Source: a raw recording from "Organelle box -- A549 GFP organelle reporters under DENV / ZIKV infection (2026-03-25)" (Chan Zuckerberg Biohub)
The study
Live A549 human lung adenocarcinoma cells, each well carrying one GFP-tagged organelle marker, were imaged every 6 h on a spinning-disk confocal in two uninfected wells, one Dengue-virus well and one Zika-virus well per marker.

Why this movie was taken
It is one of 17 uninfected control fields (wells A4 and B4; this one is B4) for the SLC3A2 marker, for comparison with 9 Dengue and 9 Zika fields. It was not chosen for any event. Left: GFP-tagged SLC3A2, a plasma membrane marker, as a maximum projection that may not span the full cell depth, shown at gamma 0.7 with fixed contrast; the brightest parts can saturate. Right: label-free phase reconstructed from brightfield, one plane. There is no nuclear or infection channel. Scale 0.353 µm per pixel. Only 4 frames, at 0, 6, 12 and 18 h after the first, so cells can move, divide or detach unseen between frames. Time zero is the first frame; the archive says only that filming began a few hours after virus was added to the infected wells. Bleaching, drift and focus are uncorrected.

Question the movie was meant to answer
Without virus, how do cell number, shape, contacts and the SLC3A2 signal compare from frame to frame over 18 h?

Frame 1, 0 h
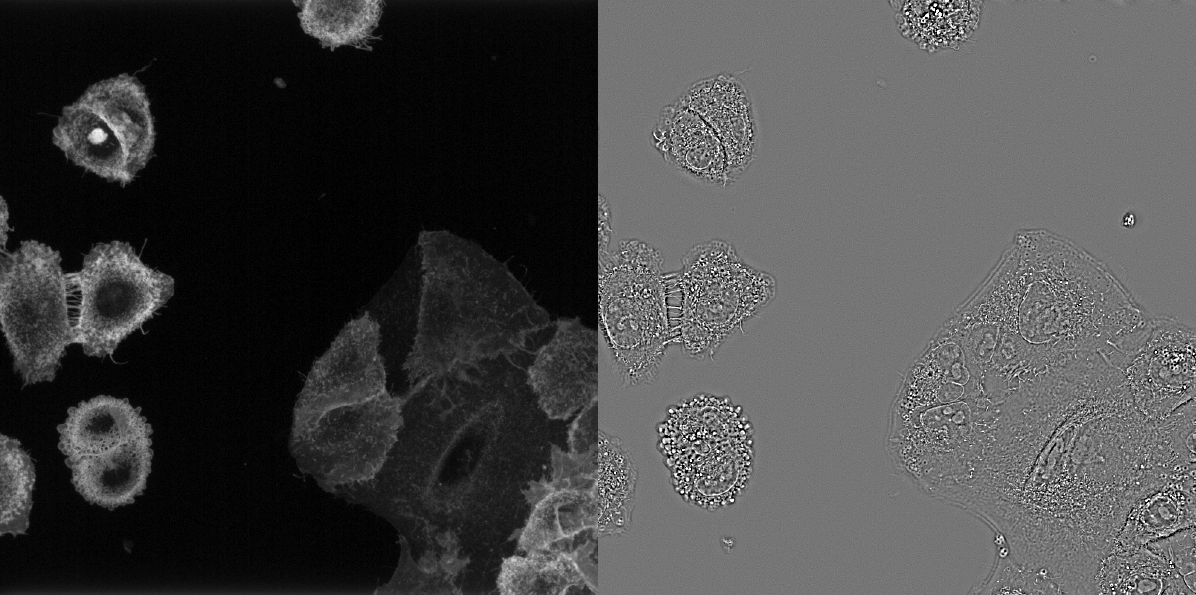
These are A549 cells, an epithelial lung tumour line that adheres, spreads, divides and tends to grow in islands. SLC3A2 (CD98hc) is a single-pass glycoprotein that pairs with light chains such as LAT1 to bring amino acid exchangers to the cell surface, and it also binds β-integrins, so it is tied to both nutrient uptake and adhesion (PMC10562705, PMC3879186). Its GFP tag outlines membrane, including fine protrusions and contacts. This virus-free well sets the baseline of growth, movement and surface signal for the Dengue and Zika wells.

The culture is sparse, with about 20 cells covering roughly a third of the field, and mixed in shape. Compact cells and pairs carry strong SLC3A2 signal over ruffled, spiky surfaces, with nuclei as dark gaps. Two neighbours are joined by a ladder of thin membrane strands, probably filopodia or retraction fibres left as they pull apart or make contact. Another pair shares a tight, SLC3A2-rich boundary; one of its cells holds a bright body about 6 µm long beside or over its nucleus, perhaps an internal membrane store. The knobbly unit below is probably two pressed-together cells, since a thin SLC3A2-lined border already runs between its two nuclei. Its knobs are refractile bodies 2–3 µm across that bulge outward under the membrane, perhaps lipid droplets or lamellar bodies. The large, flat cells of the island are much dimmer, through lower expression, thinner stacked membrane in the projection, or both; the broadest has a large oval nucleus and a second, folded nuclear outline. Most cells look attached and intact.

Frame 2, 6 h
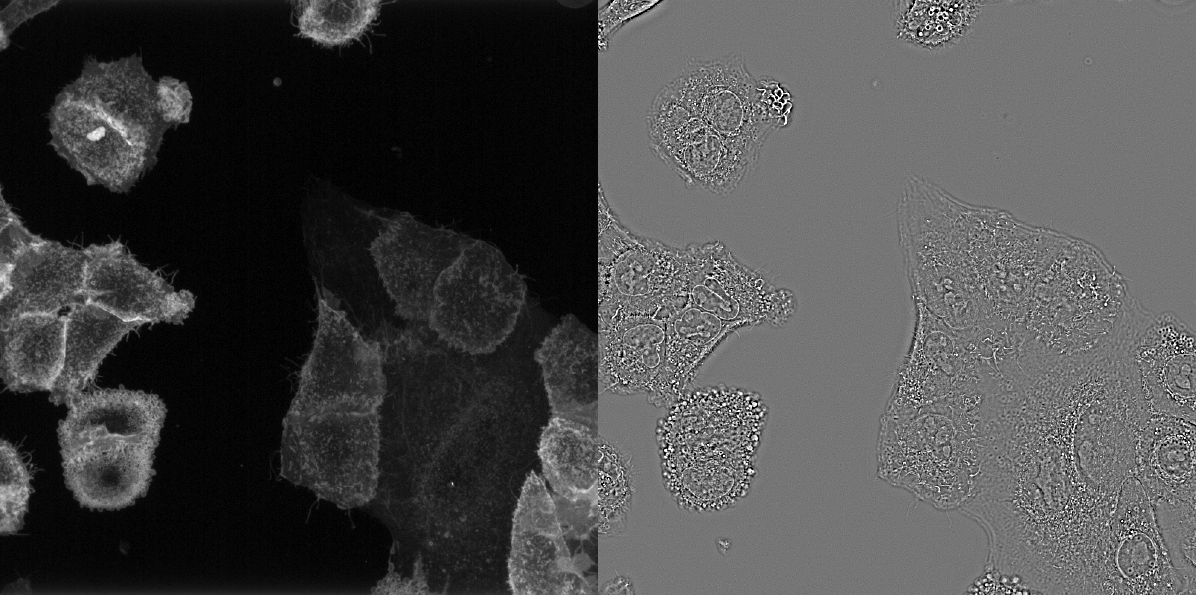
The cells are knitting together while the population probably grows; they now cover about 42% of the field, up from 35%. The two neighbours once joined by strands are now part of a compact group of about four, with straight, SLC3A2-rich borders meeting around a small gap, and short strands still bridge part of one border. This favours the strands having been contact-forming rather than a sign of separation. One division of each neighbour would give four cells, and two nuclei lying face to face across a straight border look like daughters; but a third cell already touched the pair at the field edge, so arrival could also contribute. The bright borders may reflect adhesion-linked retention of SLC3A2, or simply two membranes stacked side-on.

The upper pair has spread flatter and kept its boundary and its bright body, now reshaped but of similar area, so that body can last hours. A blebbed lobe now clings to its side: a protrusion or a rounded, possibly dying cell. The knobbly pair stays compact and studded with refractile bodies, shows a thicker internal border, and now touches the group.

At the top of the island, two cells lie where one broad cell was, probably daughters. The broad central cell stays dim and its nucleus no longer stands out as a dark gap, which may reflect a change in height or focus rather than loss of SLC3A2.

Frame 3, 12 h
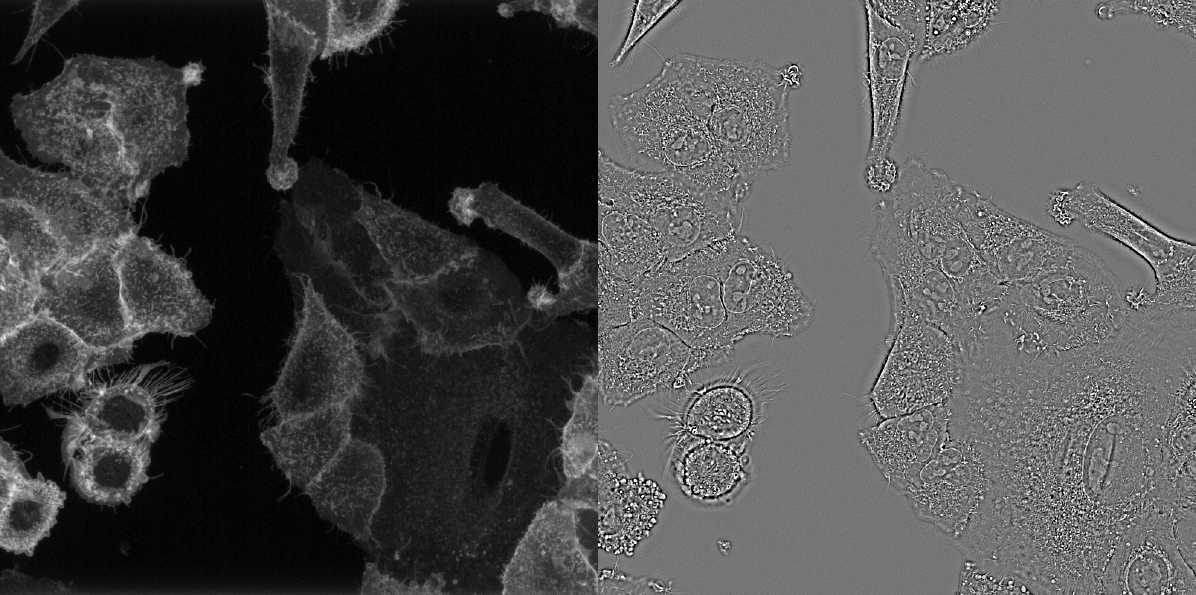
The separate groups are joining into a sheet, and cells now cover about 57% of the field. The upper pair has flattened further and now overlaps or abuts the group below, with SLC3A2-positive strands at the junction. The group's blunt, blebbed tip has become a smooth, spread edge, and the pair's blebbed lobe has shrunk to a corner knob. Similar knobs cap the elongated cells newly in view, so these are probably blebbing protrusions rather than dying cells. The pair's bright body is now small and faint: its membrane may be dispersing, though focus could contribute.

Two smooth, rounded cells sit where the knobbly pair was, and are probably that pair. Long fibres fanning from one trace an earlier, wider footprint. That cell has no visible nuclear outline and holds a central cluster of short, dense bodies, resembling condensed chromosomes, so it is probably in mitosis; its partner is equally round but shows no clear chromosomes. At mitotic entry cells dismantle focal adhesions, round up and leave retraction fibres (PMC9106588), although rounding by partial loss of adhesion can look similar (PMC10165398). A strongly knobbly cell now at the field edge leaves the pair's identity short of certain.

The island's left column now has three cells instead of two. Its lower cell has been replaced by two with adjacent nuclei, probably daughters, while the upper one stands taller and shows no nuclear outline in this plane, perhaps nearing division. The broad central cell stays dim beside brighter neighbours, consistent with thinness or low expression rather than bleaching alone.

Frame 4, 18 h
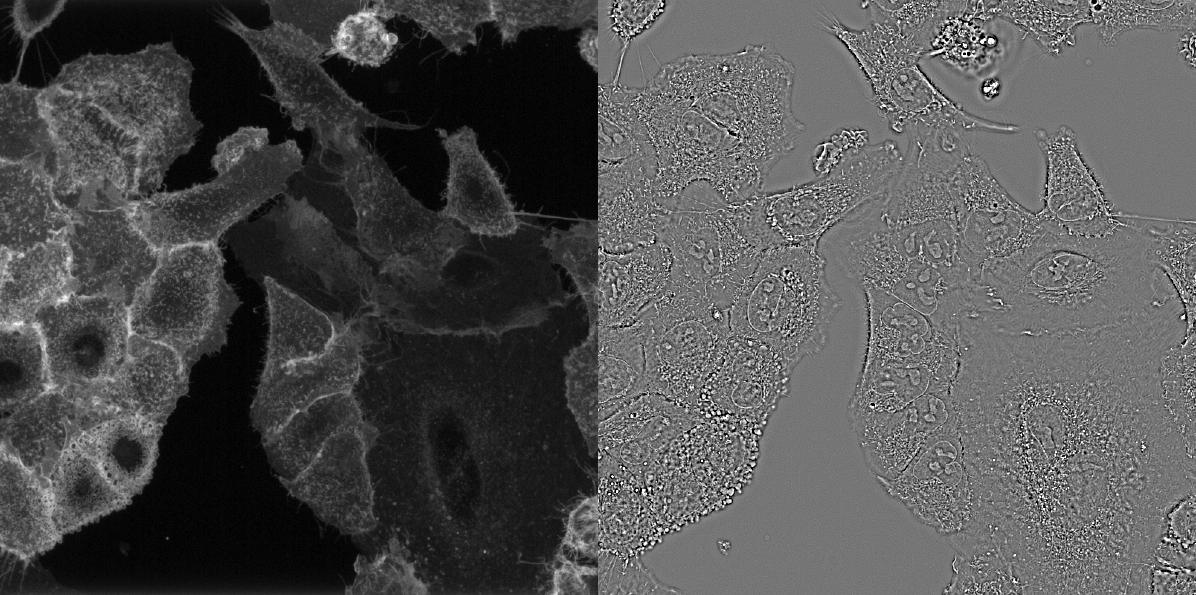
The cells have closed most of the gap within the left-hand groups, forming a nearly continuous sheet with SLC3A2-rich borders, and now cover about 71% of the field. Short, bright microvillus-like projections cover many of the flattened surfaces. The smooth rounded pair is no longer visible as such; spread, knobbly cells occupy its place, so rounding followed by respreading, probably through division, is likely, though neither cell was tracked.

An elongated cell with a blebbed knob now reaches from the sheet toward the island; its origin is unknown. The cell that had entered from above is more likely the one now spread over the island's upper tip, with processes drawn out at both ends, so a second bridge has formed by a motile cell settling there. The upper pair has lost its corner knob, which supports a transient protrusion, and its once continuous boundary is now partly a row of fine strands.

At the sheet's lower edge, SLC3A2 outlines many dark, round holes in cells packed with refractile bodies, which also bulge out along the free edge as they did in the knobbly pair; lipid droplets or lamellar bodies fit better than watery vacuoles. Since no virus is present, a vacuolated look alone cannot identify infection. Near the top, a bright, bubbled body beside a small detached sphere has appeared where a compact, droplet-filled cell stood, still tied to its neighbour by strands; that cell is probably dying, though rounding for another reason is not excluded.

The island's left column now has four cells, two of them lying where the taller upper cell stood, so it probably divided. The broad central cell stays dim, keeping signal differences cell-specific.

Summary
SLC3A2 carries amino acid exchangers to the cell surface and binds β-integrins, so its tag outlines where A549 cells ruffle, attach and meet. At 0 h, scattered compact cells, one pair linked by membrane strands, and a broad, dim island share a largely empty field. By 6 h, the strand-linked neighbours belong to a tight group with marker-rich borders, while the upper pair flattens. By 12 h, the pair reaches this group, elongated cells with blebbed knobs enter the field, and two rounded cells, one with long retraction fibres and probably in mitosis, sit where the knobbly pair was. By 18 h, the left-hand groups form a nearly continuous sheet, spread cells occupy the rounded pair's place, and cells bridge toward the island from the sheet and from above. The island's left column goes from two cells at 6 h to three, then four, probably by one division of each. One bubbled body near the top is probably dying. Overall, uninfected cells spread, multiply and join; the area they cover doubles from about 35% to 71% of the field.

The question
The movie answers this partly. Visible cell number rises across all four frames, from about 20 to about 35 by eye; one probable mitosis at 12 h and several likely daughter pairs point to division, but arrival from outside adds cells too and the shares cannot be separated. Shape shifts from compact or rounded toward flat and polygonal, clearest between 0 and 18 h, though elongated cells appear at 12 h. Contacts increase at every interval. SLC3A2 remains on surfaces and borders throughout, and its mean signal over the covered area stays within about 7%, so there is no field-wide loss; borders look bright where cells meet, while the broad island cell stays dim. Almost nothing saturates, but changing cell thickness, focus, cell mix and uncorrected bleaching still limit absolute trends. In two fields of another uninfected well the same mean rises by about a fifth to a quarter, so even controls differ. One control field cannot establish how Dengue or Zika wells differ.

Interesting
1. Some cells are packed with refractile bodies 2–3 µm across that exclude SLC3A2 inside and push the membrane out as knobs: the knobbly pair at 0 and 6 h, an edge cell at 12 h, and several cells at the sheet's lower edge at 18 h. Similar cells occur in another uninfected well. A lipid-rich or lamellar-body-rich state may pass through a lineage. The bodies are clear; their content and continuity are guesses. Frequent imaging with lipid-droplet, lamellar-body and lysosome dyes would test it.

2. The broad island cell remains dim for 18 h beside brighter neighbours, with a nucleus about 28 µm long and often a second nuclear outline, so it may be binucleate or polyploid. Flattened, enlarged, polynuclear A549 cells are known after staurosporine (PMC6199859), but this one was untreated as far as the archive says. Senescence or simple thinness, spreading SLC3A2 over more membrane, could also explain it. The dimness is clear, its cause uncertain. DNA content, senescence staining and full-depth signal per cell would separate these.

3. Blebbed knobs cap elongated cells at 12 and 18 h, and the upper pair's knob shrinks and then disappears. They may be retracting tails or pressure-driven protrusions. I am moderately confident they are not dying cells. Minute-scale imaging with actin and myosin reporters and a caspase dye would tell.

